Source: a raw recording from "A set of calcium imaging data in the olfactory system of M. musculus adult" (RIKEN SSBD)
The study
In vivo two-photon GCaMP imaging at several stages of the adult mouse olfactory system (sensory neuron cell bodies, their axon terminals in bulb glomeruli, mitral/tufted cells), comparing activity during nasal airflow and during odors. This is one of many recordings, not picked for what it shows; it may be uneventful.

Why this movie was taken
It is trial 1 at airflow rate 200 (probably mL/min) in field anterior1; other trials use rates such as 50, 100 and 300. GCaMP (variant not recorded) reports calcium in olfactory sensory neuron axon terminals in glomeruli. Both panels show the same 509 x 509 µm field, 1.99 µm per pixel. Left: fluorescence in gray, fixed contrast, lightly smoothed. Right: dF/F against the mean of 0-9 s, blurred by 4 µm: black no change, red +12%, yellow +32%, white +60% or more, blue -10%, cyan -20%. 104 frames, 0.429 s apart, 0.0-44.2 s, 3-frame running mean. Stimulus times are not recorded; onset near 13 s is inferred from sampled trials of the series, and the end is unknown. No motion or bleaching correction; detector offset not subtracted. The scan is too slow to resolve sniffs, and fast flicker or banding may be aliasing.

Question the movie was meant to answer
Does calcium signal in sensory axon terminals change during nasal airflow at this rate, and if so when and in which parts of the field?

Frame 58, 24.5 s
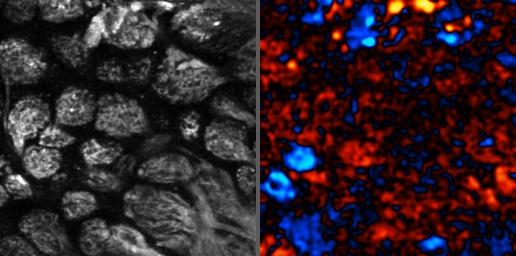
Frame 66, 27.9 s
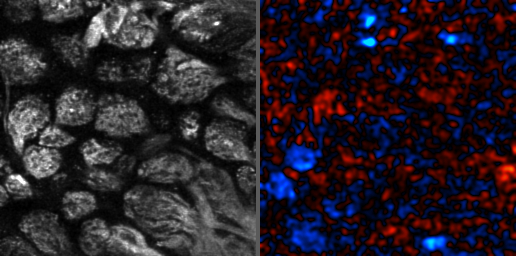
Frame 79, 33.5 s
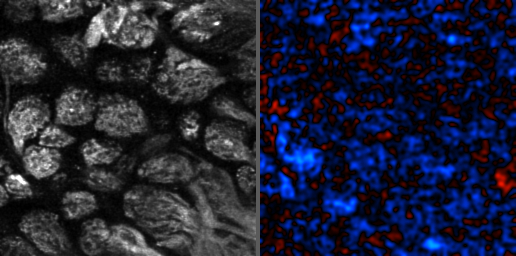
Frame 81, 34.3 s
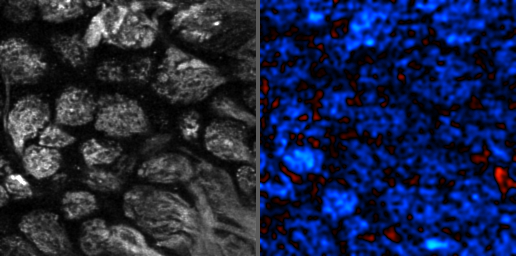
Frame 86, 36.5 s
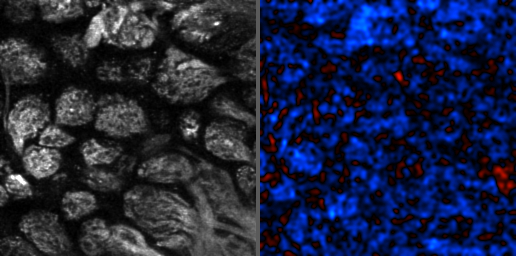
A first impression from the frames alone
A compact dip appears only when the drive ends and lasts about ten seconds. The frames show no clear dip here during airflow or at 23.6 s. A sharply bounded dip of about -14% is present at 24.5 s, stays near -15% to 27.9 s, is still clear at 34.3 s, and is largely gone by 36.5 s. Its timing differs from the other suppressed groups, which fall during airflow. Possible readings are an afterhyperpolarisation-like undershoot in axons that had been active, suppression released at offset, or a suppression that was present throughout but cancelled by a rise in the same tissue or by out-of-focus light from the active striated glomerulus (all inference). The last idea predicts a hidden dip of constant size that is unmasked when the neighbour turns off.

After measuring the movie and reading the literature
Small glomerulus brightens, then falls below its baseline
In one mouse, a small cluster of smell-nerve endings brightened at the start of nasal airflow and, in five of six recordings, then sank below its resting level for several seconds or more, during weak flow or after medium flow stopped, but not after the strongest flow.

What could not be tested comes first: the source paper was not available, stimulus times and trial order are unknown, and all six trials come from one field of one mouse.

At the lower edge of the field, a small bright lobe of sensory axons lies beneath a large striated glomerulus. The first reader saw it darken only when airflow ended. The darkening is real. In the main movie it reaches -21% just after the drive stops and recovers over about ten seconds; no other same-size patch of tissue is lower. Regions drawn independently of the dip give nearly the same values. Movement there is at most 0.1 pixel.

The timing depends on flow. The lobe brightened at onset in 6 of 6 trials and later dipped in 5 of 6. At flow 200 the reader's description largely holds: in 3 of 3 trials the lobe is ordinary among its neighbours during airflow and becomes an outlier only afterwards, although a faint dip is visible before offset in the main movie. At 50 and 100, one trial each, the dip instead begins at 16-17 s, some seven seconds before the inferred end of the air, and nothing abrupt happens at that end. At 300 the lobe stays excited throughout and returns to baseline with no clear dip.

The reading I favour is two opposing processes: a slower suppression that starts during airflow, and an excitation that grows with flow and hides it at 200 until the air stops. The excitation is the lobe's own, because the offset drop peaks inside it with a trough separating it from the striated glomerulus; blurred neighbour light is therefore unlikely. That suppression is already present during airflow at 200 is inferred, since subtracting the neighbour gives anything from -7 to -33% depending on the weight.

The main rival is simpler: an undershoot whenever the lobe's excitation ends. It fits the same 5 of 6 trials. It is opposed by 300, where the strongest excitation leaves no clear dip, and a low baseline does not readily explain that. That is one trial. Adaptation, after-hyperpolarisation and presynaptic inhibition cannot be told apart here.

The nearest result I opened is suppression of previously excited glomeruli after odors, in mitral/tufted dendrites; inhibitory odor responses are known in sensory glomeruli. This is a new case of a known kind. What remains as new is the flow-dependent sign in one sensory input, pending repeats at 50, 100 and 300 with recorded stimulus times and varied airflow duration.

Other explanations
1. The dip follows the end of the patch's own excitation, whenever that is (undershoot): fits 5 of 6 trials, since at 50-100 the excitation itself ends by about 17 s. Against: 300_1, largest and longest excitation, no clear dip. A lower tonic baseline there is a weak excuse: patch/ring baseline is 1.87, as at 50 (1.86) and 100 (1.89), and patch/field is 1.16 against 1.18-1.24. One trial at 300, so not excluded. About 25%.
2. Airflow offset itself as the trigger at every rate: against, 2 of 2 trials at 50-100. About 3%; if the air really ended early at 50-100 this would rise.
3. Out-of-focus light from the striated glomerulus hiding a constant dip: against, the spatial trough, and at 300 the patch (+0.60) exceeds the striated glomerulus (+0.45) at 20-23.6 s. About 4%.
4. Vessel or tissue displacement: against, drift at most 0.1 px and no dip at the strongest flow; no depth stack. About 6%.
5. Noise, bleaching, baseline choice: repetition, independent ROIs and field normalisation argue against; baseline choice changes size by about 1-2 points. About 2%.
Within the first two readings, receptor adaptation, after-hyperpolarisation and presynaptic (GABA-B, dopamine) inhibition are not separable.

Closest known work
Nearest opened: PMC13066794 (passages): glomeruli excited during an odor are suppressed after it. Differs: mitral/tufted dendrites, odors; the authors doubt sensory neurons alone explain it. What is left as new is a sensory-axon case with airflow, whose dip falls during weak flow, after medium flow, and not after strong flow.
PMC7335155 (passages): sensory axon terminals; inhibitory responses easier to see in glomeruli than in cell bodies; GABA-B inhibition discussed. Differs: odors; no biphasic airflow response in the passages read. Cites Inagaki et al. 2020, not opened.
PMC13116878 (passages): basal glomerular activity driven partly by airflow-evoked sensory spiking, a tonic signal that could be lost; no dip after airflow in the passages read.
PMC6768483 (passages): sensory glomeruli to airflow and pressure steps, mild suppression in dorsal bulb; no single biphasic glomerulus in the passages read.
PMC4585128 (passages): reduced test responses after 30 s of odor, not a drop below baseline.
PMC6597857 (passages): inhalation-linked suppression, in mitral/tufted cells.

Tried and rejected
Motion, texture and saturation. Neighbour light, by spatial profiles. Selection bias, by independent and anatomical ROIs; baseline, by 0-12.4 s instead of 0-9 s. The claim that a hidden dip of about -21% is measured at 200 was withdrawn, because it depends on the weight. The idea that 300_1 lacks a dip because its baseline was low was weakened. Same phenotype elsewhere: of eight compact post-offset dips in the mean of five trials, only this patch and a spot near (228,142) rise at onset; three top spots reverse sign at flow 50. One search was refused at the limit.
Processing: the 3-frame running mean can shift onsets by about 0.4 s, not by the 7 s at 50-100, and cannot make a ten-second dip. The color panel's fixed scale hides small dips. Gamma was undone but light smoothing, video compression and detector offset remain, so percentages are approximate; none would select one lobe in 5 of 6 trials.

